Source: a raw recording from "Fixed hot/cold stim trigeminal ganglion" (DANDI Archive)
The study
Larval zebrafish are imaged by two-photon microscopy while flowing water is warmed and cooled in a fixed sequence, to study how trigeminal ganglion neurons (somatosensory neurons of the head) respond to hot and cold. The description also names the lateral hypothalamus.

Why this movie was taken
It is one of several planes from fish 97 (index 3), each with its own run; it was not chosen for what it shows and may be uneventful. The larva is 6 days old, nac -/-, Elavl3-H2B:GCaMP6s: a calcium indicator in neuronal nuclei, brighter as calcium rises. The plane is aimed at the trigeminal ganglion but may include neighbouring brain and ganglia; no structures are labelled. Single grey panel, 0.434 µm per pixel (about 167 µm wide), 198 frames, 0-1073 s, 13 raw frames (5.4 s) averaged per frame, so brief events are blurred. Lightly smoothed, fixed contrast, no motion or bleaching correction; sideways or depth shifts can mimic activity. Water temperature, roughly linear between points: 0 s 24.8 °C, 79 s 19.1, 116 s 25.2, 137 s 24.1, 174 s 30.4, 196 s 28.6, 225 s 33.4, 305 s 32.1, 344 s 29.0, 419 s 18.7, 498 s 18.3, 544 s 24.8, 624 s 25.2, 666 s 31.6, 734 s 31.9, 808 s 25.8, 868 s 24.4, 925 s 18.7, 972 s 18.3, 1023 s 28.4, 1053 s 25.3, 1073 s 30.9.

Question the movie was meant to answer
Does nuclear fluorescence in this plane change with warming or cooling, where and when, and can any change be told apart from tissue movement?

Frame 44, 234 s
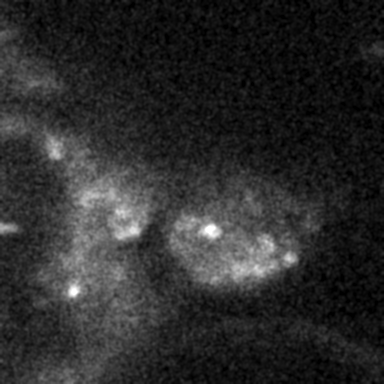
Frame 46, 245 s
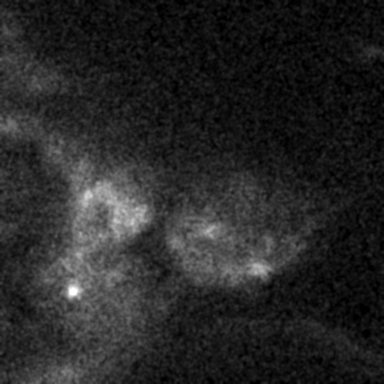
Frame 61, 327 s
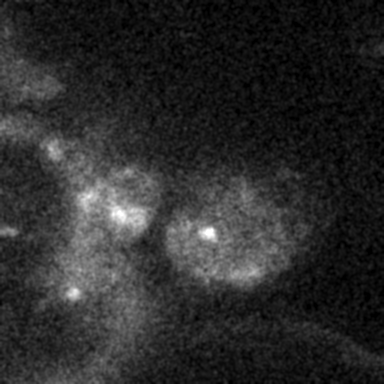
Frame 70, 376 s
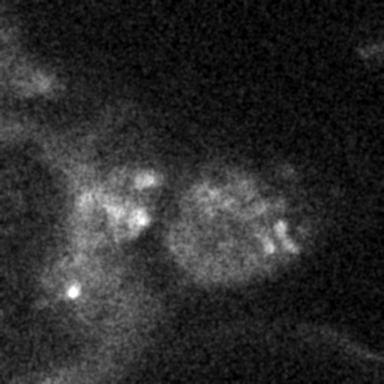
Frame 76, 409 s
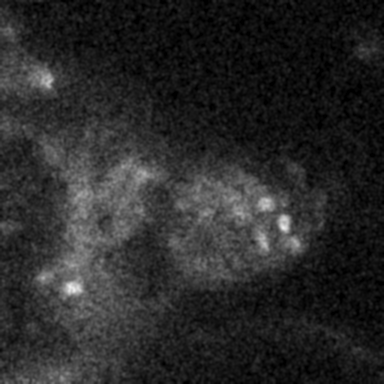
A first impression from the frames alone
Heat neuron with hysteresis: turns on only near the 33 °C peak, then stays bright at a temperature that failed to activate it before. Seen: the nucleus is absent or weak at 180-212 s (water up to 30.4 °C), intense at 234 s, brightest around 305 s, still strong at 327 s (about 31 °C), weaker at 332 s and lost by 349 s. In the second heat, which reaches only about 32 °C, the same position shows just a small faint spot at 735 s. Inference: a threshold above about 32 °C followed by sensitisation or self-sustained firing, as in a nociceptor-like cell. The fast switch-off argues against slow calcium clearance. It is one cell, and the plane moved at 234-245 s.

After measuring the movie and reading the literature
Heat-responsive ganglion cell; its apparent hysteresis is untestable here
One cell in the candidate face-sensing ganglion of a baby zebrafish glows strongly during a first warm spell and much less during a second, slightly cooler one, but whether it switches on late and then stays on cannot be tested, because the imaged slice shifted just as it lit up.

The test that the hysteresis claim needs could not be passed: rising and falling frames from the same depth. None of 10 rising-limb frames of the main movie has an adequate match on the falling limb, so hysteresis is untested.

What is seen is one real heat response. The nucleus reaches 0.6-0.7 above its surroundings between 250 and 320 s, against a baseline of 0.02 ± 0.02, and fades from 0.58 to 0.05 between 326 and 348 s as water cools from 30.9 to 28.3 °C. A depth proxy from tissue outside the ganglia barely changes during that fade, so calcium fell; the cell did not just slide away. Calling it trigeminal is inferred from the recording target.

The cell was not silent before the peak. A dot at the same place reaches 0.23 at 206 s with water at 29-31 °C, then disappears at 217-223 s, close to 33 °C. Two stacked nuclei could explain this. The jump at 234 s coincides with an image shift, and over the next 16 s the nucleus reads 0.55, 0.22, 0.21, 0.62 at nearly constant temperature. In plane 2 of the same fish a nucleus at the same registered position turns on at 217-234 s, declines from 0.52 to about 0.17 on the 32 °C plateau and is nearly dark at 326 s, 30.8 °C.

Results against this reading: rising frames are below half of their best, poor, falling matches in 6 of 10 (main) and 9 of 10 (plane 2, tiny values), and 16 of 27 heat spots across five movies are still above half at 324-334 s. Some lag or hysteresis therefore remains possible; water-to-skin delay and slow nuclear GCaMP6s would give the same sign. Only 1 of 27 spots, the target itself, has the full claimed form.

The boldest claim kept is narrow: this nucleus answered the second heating less, in 2 of 2 runs in which it is seen. Second-heat frames matched in temperature and surrounding tissue lie below half of first-heat frames in 19 of 19 (main) and 18 of 19 (plane 2), each set being one event. In plane 2 depth may contribute (correlation 0.77). It is not a rule: 14 of 27 spots do it, 13 do not. The cause is untested: adaptation, or a peak of 31.9 instead of 33.4 °C. It gives no support to lasting sensitisation.

Frame averaging cannot create a 100 s response but can mix depths and blur timing. The nearest paper opened, on mouse warm-excited C-fibres, already shows absolute-temperature-dependent afferents; only the larval fish example is left. No source paper was found. A calcium-independent nuclear label and repeated symmetric ramps would decide.

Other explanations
1. True threshold above 32 °C with sensitisation or self-sustained firing (about 0.1). For: 0.58 at 30.9 °C falling against 0.05 at 30.2 °C rising; plane 2 starts only at 217-228 s, 32.5-33 °C; the rise/fall counts above. Against: no depth-matched rising frames; signal already at 29-31 °C at 174-212 s; persistence absent in plane 2; weaker, not stronger, second response; 1 of 27 spots has this form.
2. Pure depth artefact, a constantly bright nucleus moved into view (about 0.05). For: the threefold swing during movement at 234-250 s. Against: it fades from 0.58 to 0.05 at 326-348 s while the proxy stays +0.02 to +0.03, and is dark in well matched second-heat frames.
3. Two nuclei stacked in depth, one seen at 174-212 s, another from 234 s (about 0.2). For: the early bump is absent in plane 2 (0.01) and there is a dip between. Against: same lateral position within 2 px. It would restore a high threshold for the second nucleus but would not show hysteresis.
4. Bleaching, saturation or noise: rejected. Local ring 0.25 at both 174-212 s and 700-750 s; saturated pixels 0.03%; over 30 baseline SDs.
5. Averaging: 13 raw frames (5.4 s) per frame, smoothing and fixed gamma cannot create a 100 s bright phase, but they can mix depths within a frame and blur on/off timing by a frame; slow nuclear GCaMP6s and water-to-skin lag can delay the fall.

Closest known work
Nearest: PMC7272120 (opened, passages): mouse polymodal C-fibres excited by warming, responding more at 32-42 °C than 22-32 °C. Same: heat-excited primary afferents depending on absolute temperature. Differs: mammal, spike recordings; the passages read do not test persistence on cooling. What is left as new: only an example in a larval fish ganglion.
PMC9946826 (opened, passages): sustained warm responses in mouse insular cortex, citing sustained C-fibre firing. Differs: cortex, mouse.
PMC12222022 (opened, passages): mouse trigeminal imaging with heat cells and sensitisation after PGE2. Differs: sensitisation by inflammation; no falling-limb test in the passages read.
PMC2910000 (opened, passages): rat trigeminal heat nociceptors; its reference list names Beitel and Dubner on fatigue and adaptation of C polymodal nociceptors (title only, not read), a lead for a weaker second response.
PMC6078794 (tried from memory, not in the open collection): content untested.

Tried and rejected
Whole-field correlation as a depth measure was replaced by one excluding both ganglia. Matching main-movie states to plane 2 frames did not tell the direction of movement: all states matched plane 2 best at 228-255 s. The claim in my first draft that a fish 60 cell (218,224) halves its second response is withdrawn: with another baseline and window it is 0.14 against 0.15 (0.12 against 0.25 early and 0.14 late). Automatic heat-spot counts are descriptive: many spots are weak (0.02-0.1) and fish 97 drifts. Symmetric thresholds cannot be tested with one fixed protocol.

